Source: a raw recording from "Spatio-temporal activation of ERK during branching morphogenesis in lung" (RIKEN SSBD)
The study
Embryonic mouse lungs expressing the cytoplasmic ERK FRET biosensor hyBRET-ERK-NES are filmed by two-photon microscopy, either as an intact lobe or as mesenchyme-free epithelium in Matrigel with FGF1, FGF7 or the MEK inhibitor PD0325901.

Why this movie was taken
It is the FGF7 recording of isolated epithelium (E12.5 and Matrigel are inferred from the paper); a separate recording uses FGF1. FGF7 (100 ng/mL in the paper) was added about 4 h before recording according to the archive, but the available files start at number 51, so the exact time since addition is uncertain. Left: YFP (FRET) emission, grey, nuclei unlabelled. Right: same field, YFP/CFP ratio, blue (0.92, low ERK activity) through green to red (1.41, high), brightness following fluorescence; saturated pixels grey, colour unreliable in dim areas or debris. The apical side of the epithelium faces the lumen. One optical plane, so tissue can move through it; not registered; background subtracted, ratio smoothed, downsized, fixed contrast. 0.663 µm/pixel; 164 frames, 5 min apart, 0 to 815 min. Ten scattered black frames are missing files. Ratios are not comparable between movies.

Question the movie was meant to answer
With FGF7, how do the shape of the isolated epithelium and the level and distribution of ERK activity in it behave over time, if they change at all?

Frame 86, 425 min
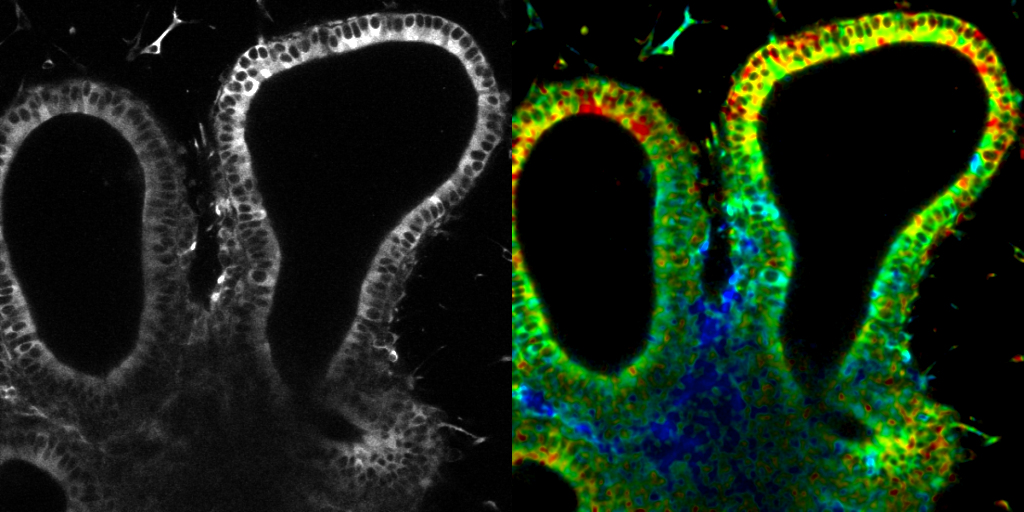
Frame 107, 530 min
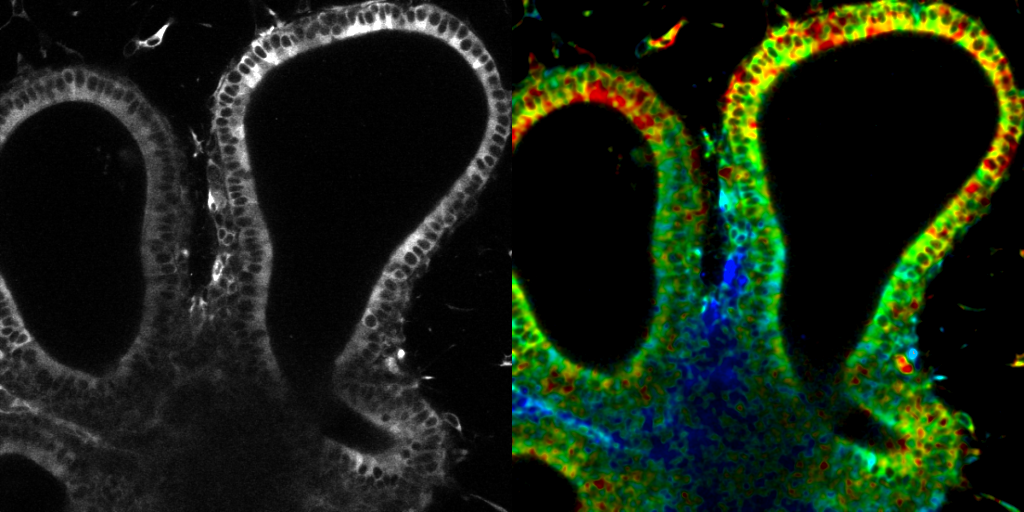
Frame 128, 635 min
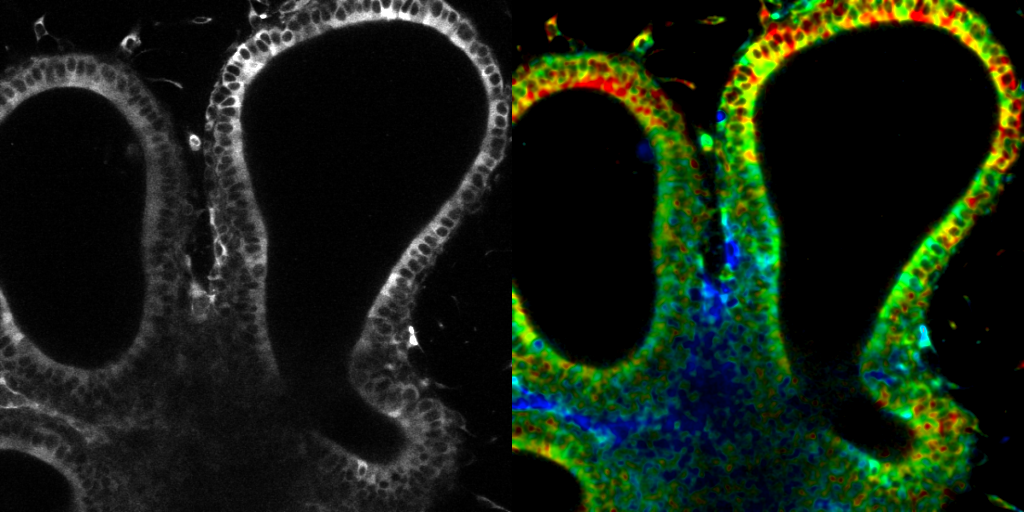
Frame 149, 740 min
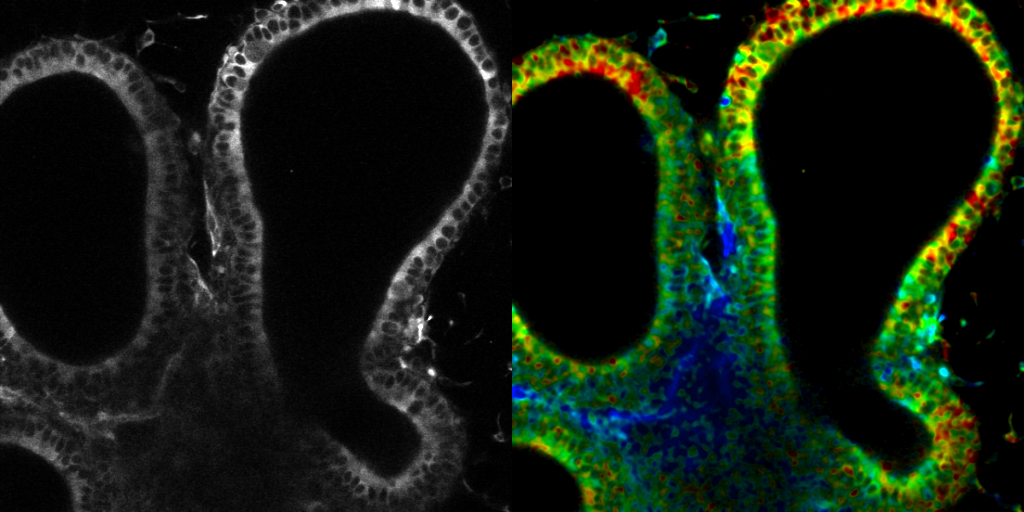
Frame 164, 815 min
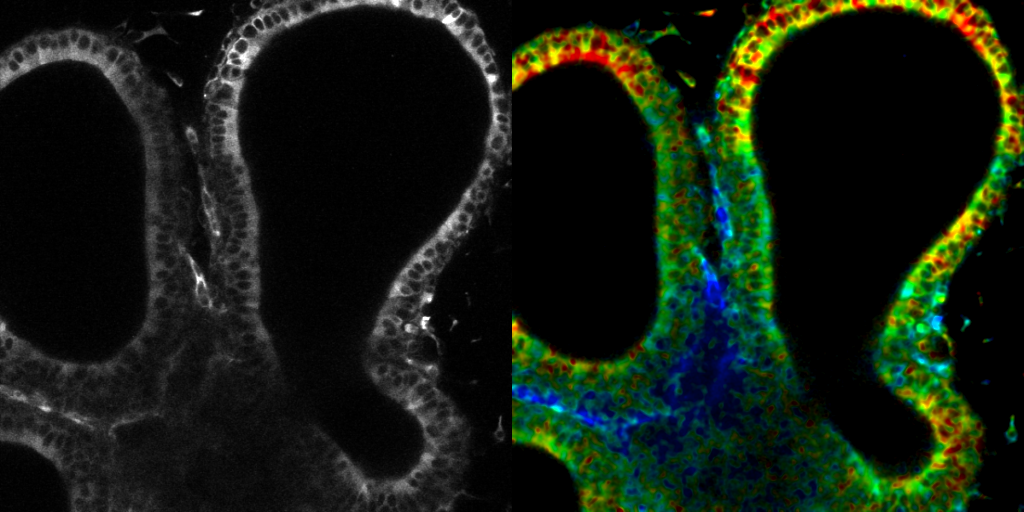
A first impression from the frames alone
Opposite walls of the same lumen hold different ERK levels. Seen: after about 425 min the free wall carries high and intermediate ratios down toward the side pouch. At the same axial level, the wall facing the bud stays taller and lower in ratio. The bud's flank facing the stalk is also low. Inference: both walls share one lumen and the same medium, so distance from the tip, a luminal signal or bulk ligand cannot alone explain the difference. A side-specific cause is needed, such as cleft contact, poor ligand or nutrient access, confinement limiting stretch, or residual stromal cells. Known: FGF7 acts through epithelial FGFR2b, and stretch can activate ERK in other epithelia.

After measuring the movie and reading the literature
Facing walls of one lung sac differ in signalling
In one piece of embryonic lung lining swelling in growth factor FGF7, the middle stretch of the thin outer wall comes to show more growth-signal (ERK) activity than the thicker wall opposite it; the cause is untested and may simply be that the two stretches came from different parts of the bud.

First, what cannot be settled here: whether the neighbouring bud, stromal cells, poor access to FGF7, cell fate or depth causes the difference. The movie shows one sac in one plane, and no isolated-branch or 3D control is available.

The difference itself is present. In a thin luminal strip at 150-230 µm from the cap, the two walls were alike early and the free wall then pulled ahead to +0.109. It was higher in 29 of 29 measured frames from 100 to 129 and 31 of 31 from 130 to 164 at every strip depth tried, and clipping of the colour scale cannot explain it. It holds at matched brightness and at equal image height. It is narrower than first described: not significant at frame 86 and nearly absent toward the side pouch. Measured from the sac's base, a small gap exists early and only grows from +0.027 to +0.069. Single-plane viewing and ratio smoothing remain possible contributors.

The first reader argued that both walls lie equally far from the tip, so something side-specific is needed. Tracking weakens that. Texture starting 130-170 µm from the cap ended at 203-225 µm on the free wall and 114-147 µm on the facing wall. Late cells at equal distance thus have different origins. Ratio also follows distance, curvature and thinness, and adding the last two reduces the side term from 0.038 to 0.024 without removing it.

The evidence on a side-specific remainder is mixed. Ratio gain was larger on the free wall for 11 of 15 overlapping tracked positions, and 8 of 9 starts at 130-210 µm ended higher there; but 3 of 6 starts nearer the cap did not, two of them ending far lower. At matched thickness the free wall is not higher, though that comparison is confounded.

FGF1 does not decide it. Opposite walls differ there too, in 10 of 10 measured frames to frame 22 and reversed at 24, but the lower wall in ratio sits in a notch between two buds with stromal-like cells. A cleft or stromal cause therefore stays open. In-plane stretch is disfavoured because most tracked free-wall segments shortened.

Nearest in print is PMC11364422: ERK rises with section curvature in mesenchyme-free lung epithelium under FGF10, with thicker concave regions. What is left as new is an opposite-wall time course in one FGF7 sac. The source paper was not readable. I favour unequal unfolding of a known pattern, at about even odds.

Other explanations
1. Cleft-specific cause (FGF7 depletion, poor access, contact, residual stromal cells), about 28%. For: both flanks of the cleft are low, stromal-like cells sit in it, some cohorts diverge, and the lower FGF1 wall is also in a notch with stromal-like cells. Against: the bud's bottom wall is also low, but that wall borders other tissue, so this is weak. Untested.
2. Optical or plane artefact (depth, oblique cut, haze from the low-ratio core, colour-channel attenuation), about 12%. For: single plane, smoothed ratio, dimmer facing wall. Against: holds at matched brightness, at four strip depths. Depth not testable.
3. Stretch raising ERK on the free wall, about 10%. For: it thins from 35 to 24 µm. Against: its tracked segments end at 0.50-1.12 of starting length, most below 1. L segments also vary (0.74-1.26), so this is a weak contrast. Widening out of the plane is unseen.

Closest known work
Nearest: PMC11364422 (passages read). Mesenchyme-free mouse lung epithelium with FGF10 and an ERK FRET biosensor: ERK correlates with section curvature (R2 0.41 at E12.5, 0.45 at E13.5, 0.003 at E14.5), FGF10 uptake showed no curvature dependence, and epithelium is thinner at tips, thicker in ducts and concave regions. Same: preparation, readout, high ERK on protruded walls. Left as new: a time course under FGF7 and a comparison of opposite walls of one lumen, in one sac.
PMC8126414 (passages read): pERK at tips, shown for an isolated ureteric bud and stated for isolated tubes; no opposite-wall comparison in the passages read.
PMC5112504 (abstract only): bladder distension activates ERK in urothelium.
Miura & Shiota 2002 (FGF depletion as lateral inhibition in lung epithelium): seen only as a reference in PMC11364422, not opened.

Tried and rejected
Brightness: rejected by matching. Strip depth and colour clipping: rejected. Extension down to the pouch: not supported. Clean onset at 425 min: not supported. Absence of any early difference: true from the cap, false from the base. FGF1 as a neighbour-free control: withdrawn after viewing the notch. Cohort divergence: only partly held; my first version left out the 70 and 90 starts and the intermediate windows. Thickness matching: against a side effect but confounded with distance. Stretch: disfavoured in plane only. FGF1 curvature is noisy (upper wall more bowed in 10 of 11 frames, not in frame 9).

